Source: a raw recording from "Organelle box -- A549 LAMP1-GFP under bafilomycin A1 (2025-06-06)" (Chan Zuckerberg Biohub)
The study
Live A549 human lung adenocarcinoma cells, GFP-tagged at the endogenous LAMP1 gene (a lysosome marker), were given bafilomycin A1 (5 or 50 nM), which blocks lysosomal acidification, or the vehicle DMSO, and imaged from about 3 h or about 20 h after treatment. Nine fields were filmed per condition, one well each; fields of one well may overlap and are not independent replicates.

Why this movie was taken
It is one field of well 05, uninfected cells given 5 nM bafilomycin 3 h before the first frame; nobody chose it for what it shows. Four panels show the same field: top left, LAMP1-GFP; top right, brightfield, one plane; bottom left, nuclear stain; bottom right, GFP (green) merged with the nuclear stain (magenta). Only 4 frames, at 3, 4.65, 5.65 and 6.65 h after treatment, so cells can move, divide or detach unseen between them. Spinning-disk confocal, 0.349 µm per pixel. GFP is a maximum projection that may not span the whole cell depth. Contrast is fixed, with gamma 0.7; the brightest parts can saturate. Bleaching, drift and focus are not corrected. There is no untreated frame in this movie; DMSO wells are separate movies.

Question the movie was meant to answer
Do the LAMP1-GFP signal, its distribution, or the cells' appearance change between 3 and 6.65 h in 5 nM bafilomycin, and if so how?

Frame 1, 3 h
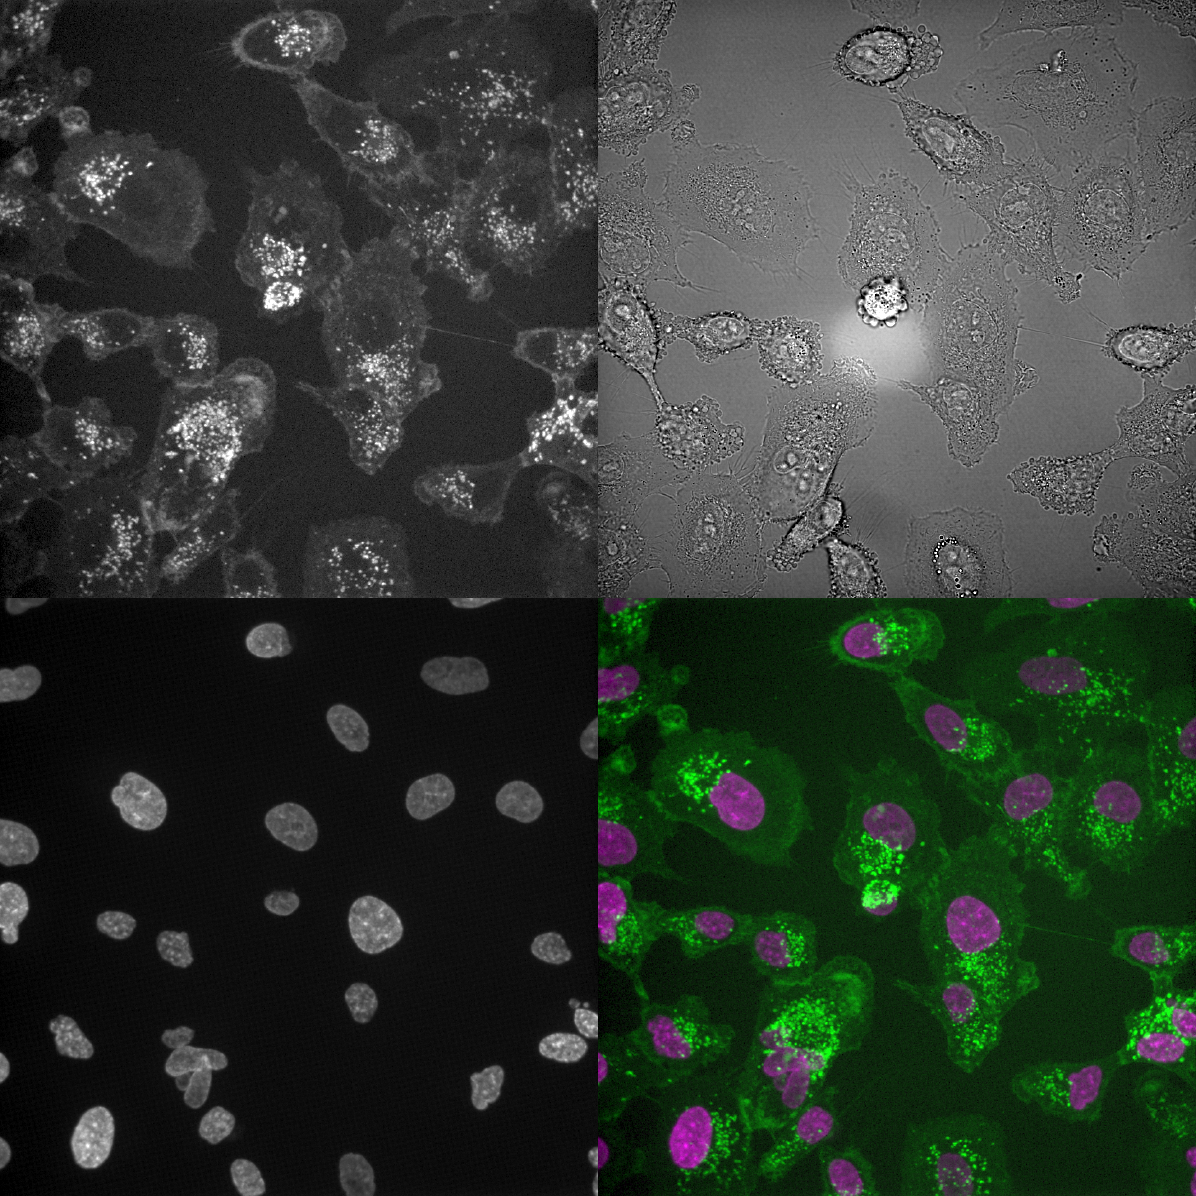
These A549 lung carcinoma cells carry GFP on their own LAMP1, a heavily glycosylated protein of the late endosome and lysosome membrane, so the marker reports where that membrane is, not how acidic the lumen is. Normally the V-ATPase pumps protons into these organelles, activating hydrolases that digest endocytic and autophagic cargo, while motors move them between the nucleus and the periphery. Bafilomycin blocks the pump, and responses differ between cells: mast cell granules swell (PMC5584528), whereas in HeLa cells endosomes still gather beside the nucleus (PMC12563051). This movie asks what 5 nM does over the next few hours.

Three hours into treatment, most cells are attached, and their LAMP1 compartments are discrete puncta, mostly clustered beside the nucleus. Fainter LAMP1 signal outlines cell margins and a thin intercellular process, probably a small plasma-membrane pool. Many cells, at least ten of about thirty, carry small round blebs, bulges that form where membrane lifts off the actin cortex under internal pressure. Blebbing accompanies spreading, migration and death alike (PMC6391022), so it does not mark these cells as dying. One cell has rounded up beside a spread neighbour, with large blebs, a small intact nucleus and dense, bright LAMP1 puncta. A large cell has several overlapping nuclei or a deeply lobed one, with densely packed lysosomes. A vehicle field at the same age also shows blebbed and rounded cells and similar perinuclear LAMP1 clusters, so none of this points to the drug.

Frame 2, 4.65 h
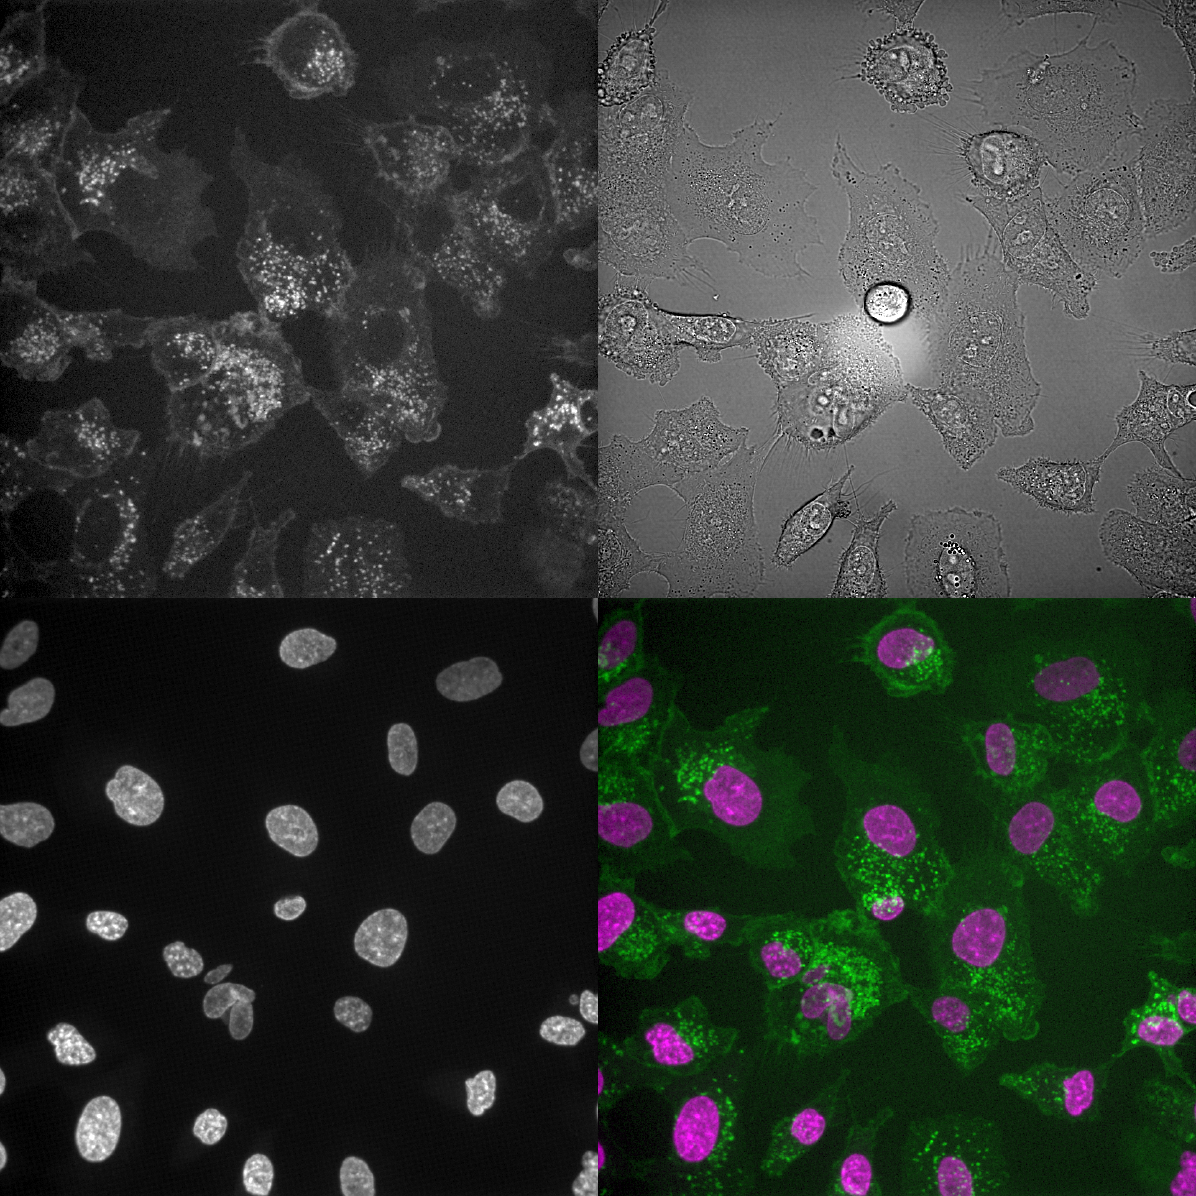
The cells are losing their surface blebs while they crawl, so the cortex is reattaching to the membrane in most of them; a few, including the cell near the top edge and one in the upper-left corner, still bleb. One elongated cell moved toward its right-hand neighbours and became compact, trailing fine fibres. The multinucleated cell advanced about 26 µm against a smaller neighbour, roughly 16 µm per hour, carrying its nuclear lobes in nearly the same arrangement. The left-edge cell spread and its tailed nucleus filled out, while a cell at the right edge pulled out of view, leaving fibres. Energy supply and actin-based motility therefore seem largely intact.

LAMP1 puncta are dimmer by about a third but remain discrete and mostly perinuclear, with no field-wide swelling; in the central cell the cluster looks looser. A vehicle field dimmed by about a quarter over the same interval, so bleaching or another shared imaging change is likelier than lysosome loss. Nuclear stain instead brightened without general shrinkage, probably continued dye uptake rather than chromatin condensation.

The rounded cell became smooth and spherical. Its LAMP1 fell only about as much as the field, and discrete puncta still surround its intact small nucleus, so these frames do not show membrane failure or death. The multinucleated cell shows dark vacuole-like bodies up to about 4 µm wide against its nuclei; they may have lain outside the brightfield plane at 3 h, and their identity is unclear.

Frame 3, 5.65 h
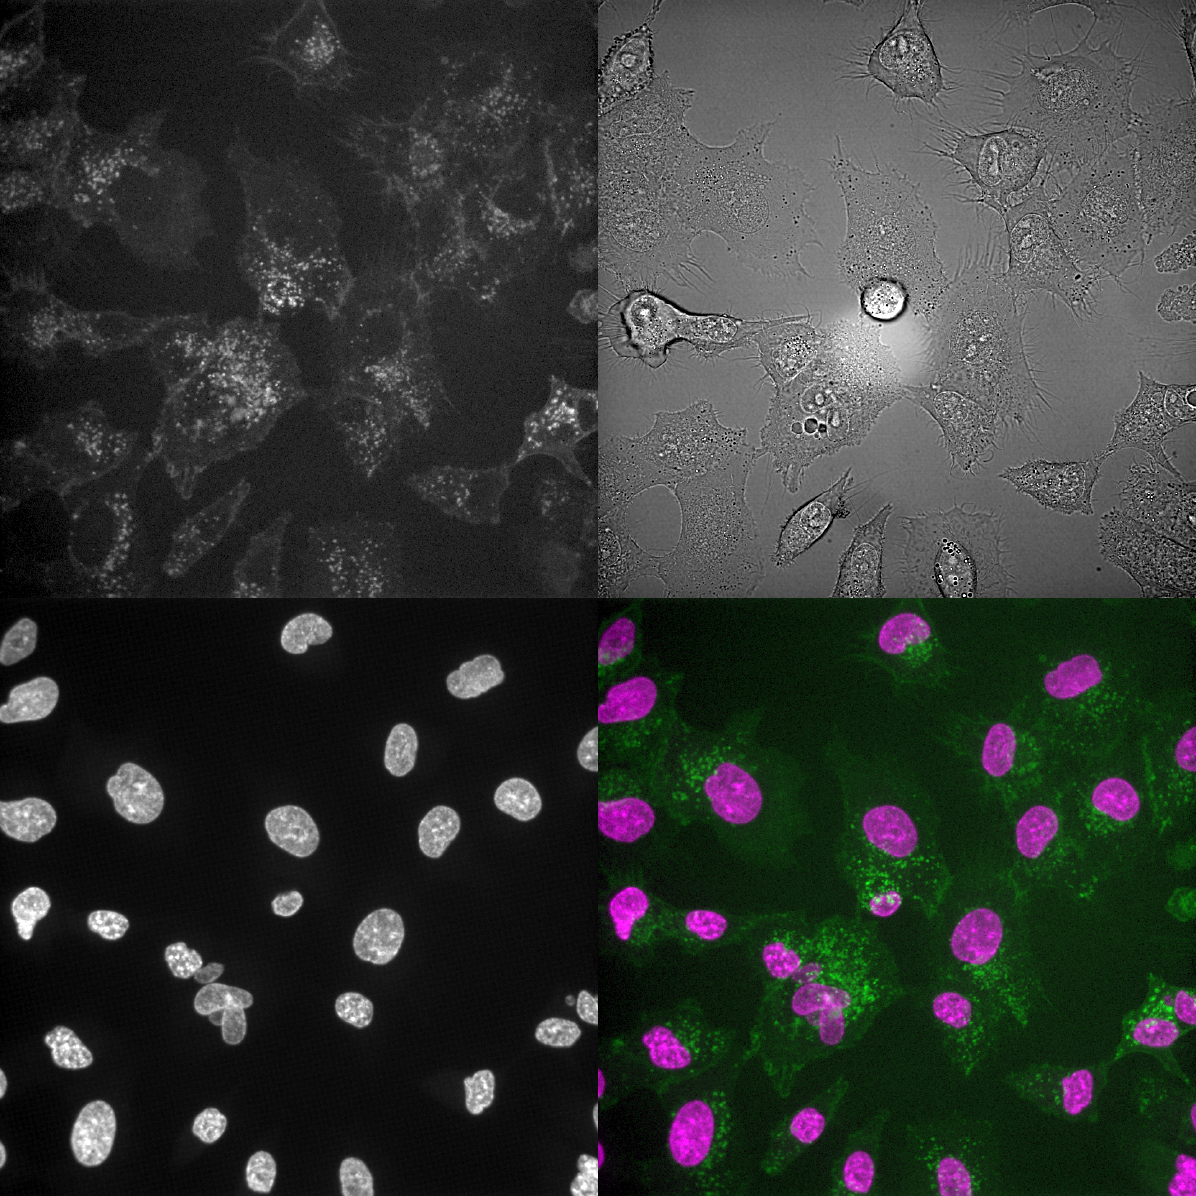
The cells have largely exchanged blebs for fine straight fibres, pulling in their margins while staying anchored. The cell near the top edge went from round and blebbed to a compact triangle, cells in the upper right and centre-right now bear fringes of retraction fibres, and the left-edge cell gathered into a thick body with a thin skirt. Actomyosin contraction outpacing adhesion probably explains this, although a focal plane nearer the substrate would also reveal more fibres. Vehicle cells lost blebs and gained similar fringes over the same hours, which argues against a bafilomycin-specific response and leaves recovery from handling, light exposure or ordinary migration.

Some nuclei deformed as their cells drew in: the top cell's became kidney-shaped, indented beside its lysosome cluster, and the left-edge one regained the narrow tail it had at 3 h. The nucleus of the spread upper-right cell wrinkled and its outline shrank by about a fifth.

LAMP1 dimmed by nearly another third, against a quarter in a vehicle field, still as discrete puncta largely clustered beside nuclei, while nuclear stain rose further; shared bleaching and dye uptake remain the simplest readings. The multinucleated cell's vacuoles are now distinct but show no clear LAMP1 rim, so they cannot be called swollen lysosomes. The spherical cell remains in place, its small nucleus intact and little changed. A knobbly cell margin has come into view at the right edge.

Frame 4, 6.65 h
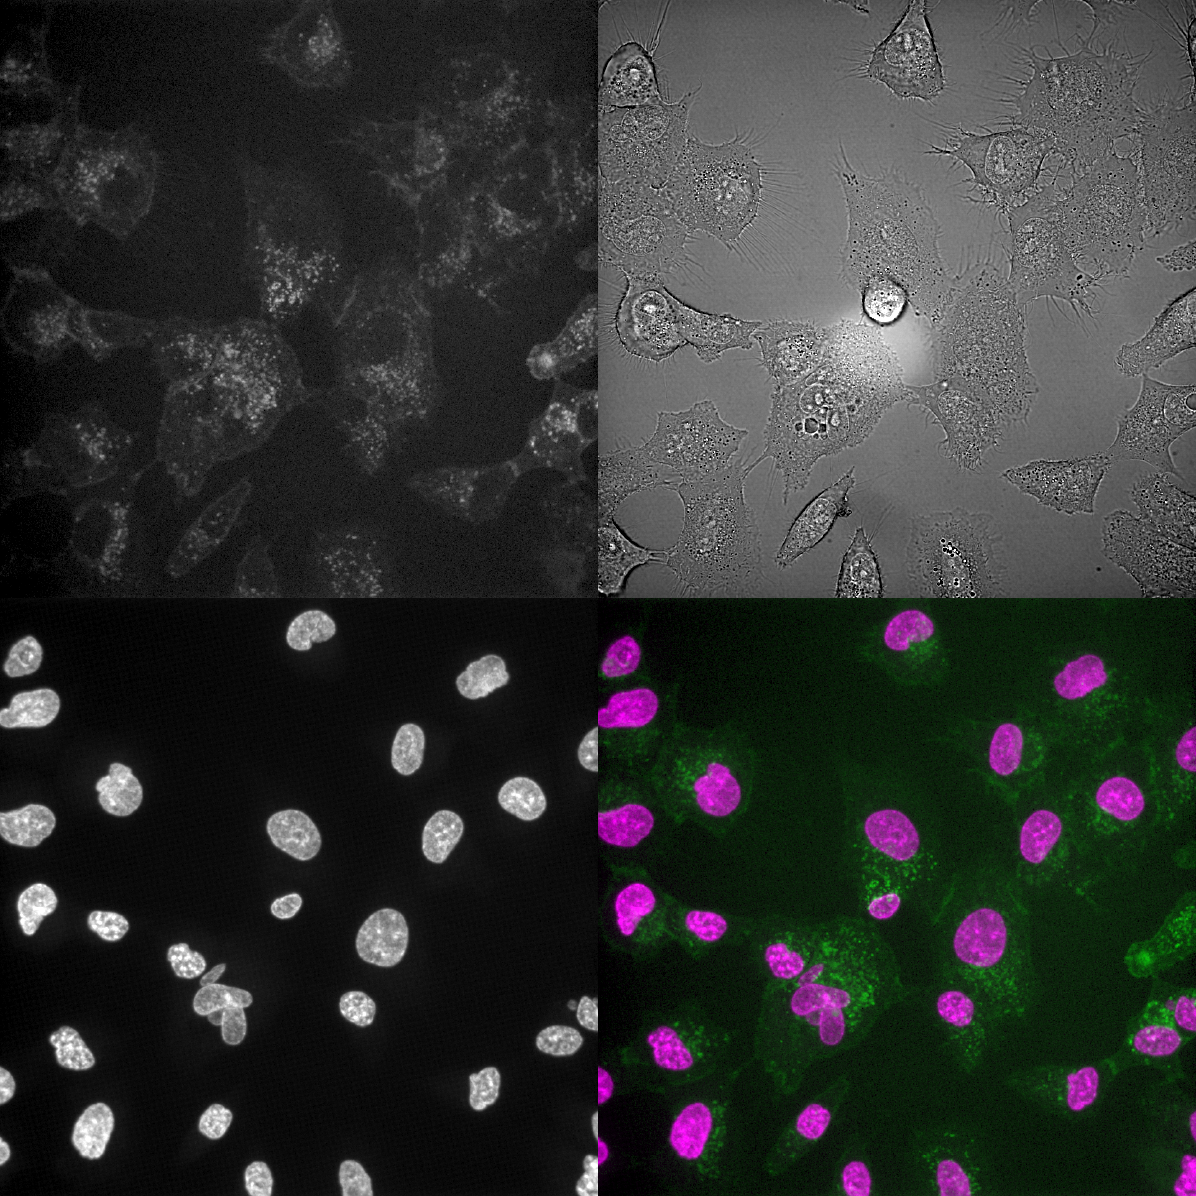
The cells are still remodelling their adhesions rather than dying together. The broad cell at upper left withdrew its wide, thin lamella, leaving a fan of retraction fibres. Its nucleus lost about 30% of its outline area, and a notch it already had became a more lobed margin, probably because a less spread cell no longer holds its nucleus flat; in spreading cells, nuclei likewise flatten and lose their folds (PMC8730821). The left-edge cell went the other way, broadening from its thick, contracted body though its nucleus kept its tail, so contraction here is partly reversible. The upper-left corner cell gave up its blebs for a smooth margin and long fibres.

The cell whose margin appeared at the right edge by 5.65 h has now crawled well into the field; it could be the one that left across that edge before 4.65 h. It bears a rounded LAMP1 patch near its leading tip, either clustered lysosomes or folded surface membrane.

LAMP1 dimmed further but stays in discrete, mainly perinuclear puncta, without field-wide swelling or dispersal. The multinucleated cell keeps its vacuoles, and its smallest nuclear body has narrowed again. The spherical cell persists with its nucleus intact and LAMP1 puncta around it.

Over 3.65 h, then, dimming is the consistent LAMP1 change, about 64% for puncta, but a vehicle field lost about 58% and another imaged from 20 h about 65%. It therefore gives no evidence of a bafilomycin effect, and bleaching is the likeliest cause.

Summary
Lysosomes in these A549 cells depend on the V-ATPase to acidify their lumen and activate digestion. Bafilomycin blocks that pump, but LAMP1-GFP marks the membrane, not pH, so pump inhibition is assumed here, not shown. At 3 h, most cells were attached and many carried blebs; LAMP1 puncta clustered beside the nucleus, with weaker signal at cell margins. By 4.65 h, puncta were dimmer but discrete, most blebs had shrunk or gone, several cells had crawled, and a multinucleated cell had moved about 26 µm against a neighbour and showed vacuoles. One rounded cell lost its blebs and became a smooth sphere; its LAMP1 faded only with the field, and its nucleus and puncta persisted to the end, so its fate is unresolved. By 5.65 h, several cells had retracted, leaving fibres, and some nuclei had deformed. At 6.65 h, the broad upper-left cell had withdrawn its lamella while a contracted left-edge cell had broadened again. LAMP1 dimmed throughout, whereas nuclear stain roughly doubled. No field-wide death occurred.

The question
Yes, signal and appearance change, but not in a way that separates 5 nM bafilomycin from vehicle. Punctate LAMP1-GFP fell by about 64%, against 58% in a DMSO field over the same hours. A DMSO field imaged from 20 h started equally bright and fell 65%, so the loss follows imaging rather than drug, and bleaching is the likeliest cause. Distribution changes little: puncta remain discrete and mainly perinuclear, loosening in the central cell by 4.65 h, with no general swelling detected, though small size changes could be missed at this resolution. Appearance shifts from blebs to retraction fibres, with nuclear deformation, and DMSO fields show the same bleb-to-fibre shift. Only a few fields were compared and there is no pre-treatment frame, so a subtle drug effect is not excluded.

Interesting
1. The multinucleated cell carries vacuoles up to about 4 µm wide from 4.65 h, without a clear LAMP1 rim. They look dark where nucleoli look bright, which suggests fluid rather than lipid, perhaps macropinosomes or swollen early endosomes. A DMSO cell developed a ring of similar vacuoles by 6.65 h, so bafilomycin is not required. Dextran uptake with EEA1, Rab7 and lipid-droplet labels would identify them.

2. Nuclei appear to follow cell spreading. The upper-left nucleus lost about 30% of its outline and became more lobed as its lamella withdrew between 5.65 and 6.65 h, and an upper-right nucleus shrank by about a fifth and wrinkled as its cell drew in by 5.65 h. The left-edge nucleus lost its tail when its cell spread and regained it on contraction. Loss of flattening by the surrounding cell is likely, though order within each interval is unseen. Frequent imaging of actin and lamin A/C, with and without myosin inhibition, would test it.

3. Cells exchange blebs for retraction fibres between 3 and 5.65 h, in vehicle as well as drug. Recovery from handling before imaging, or a contractile response to light, could each do this. Comparing cells imaged every few minutes with cells left dark until 6.65 h would separate them.

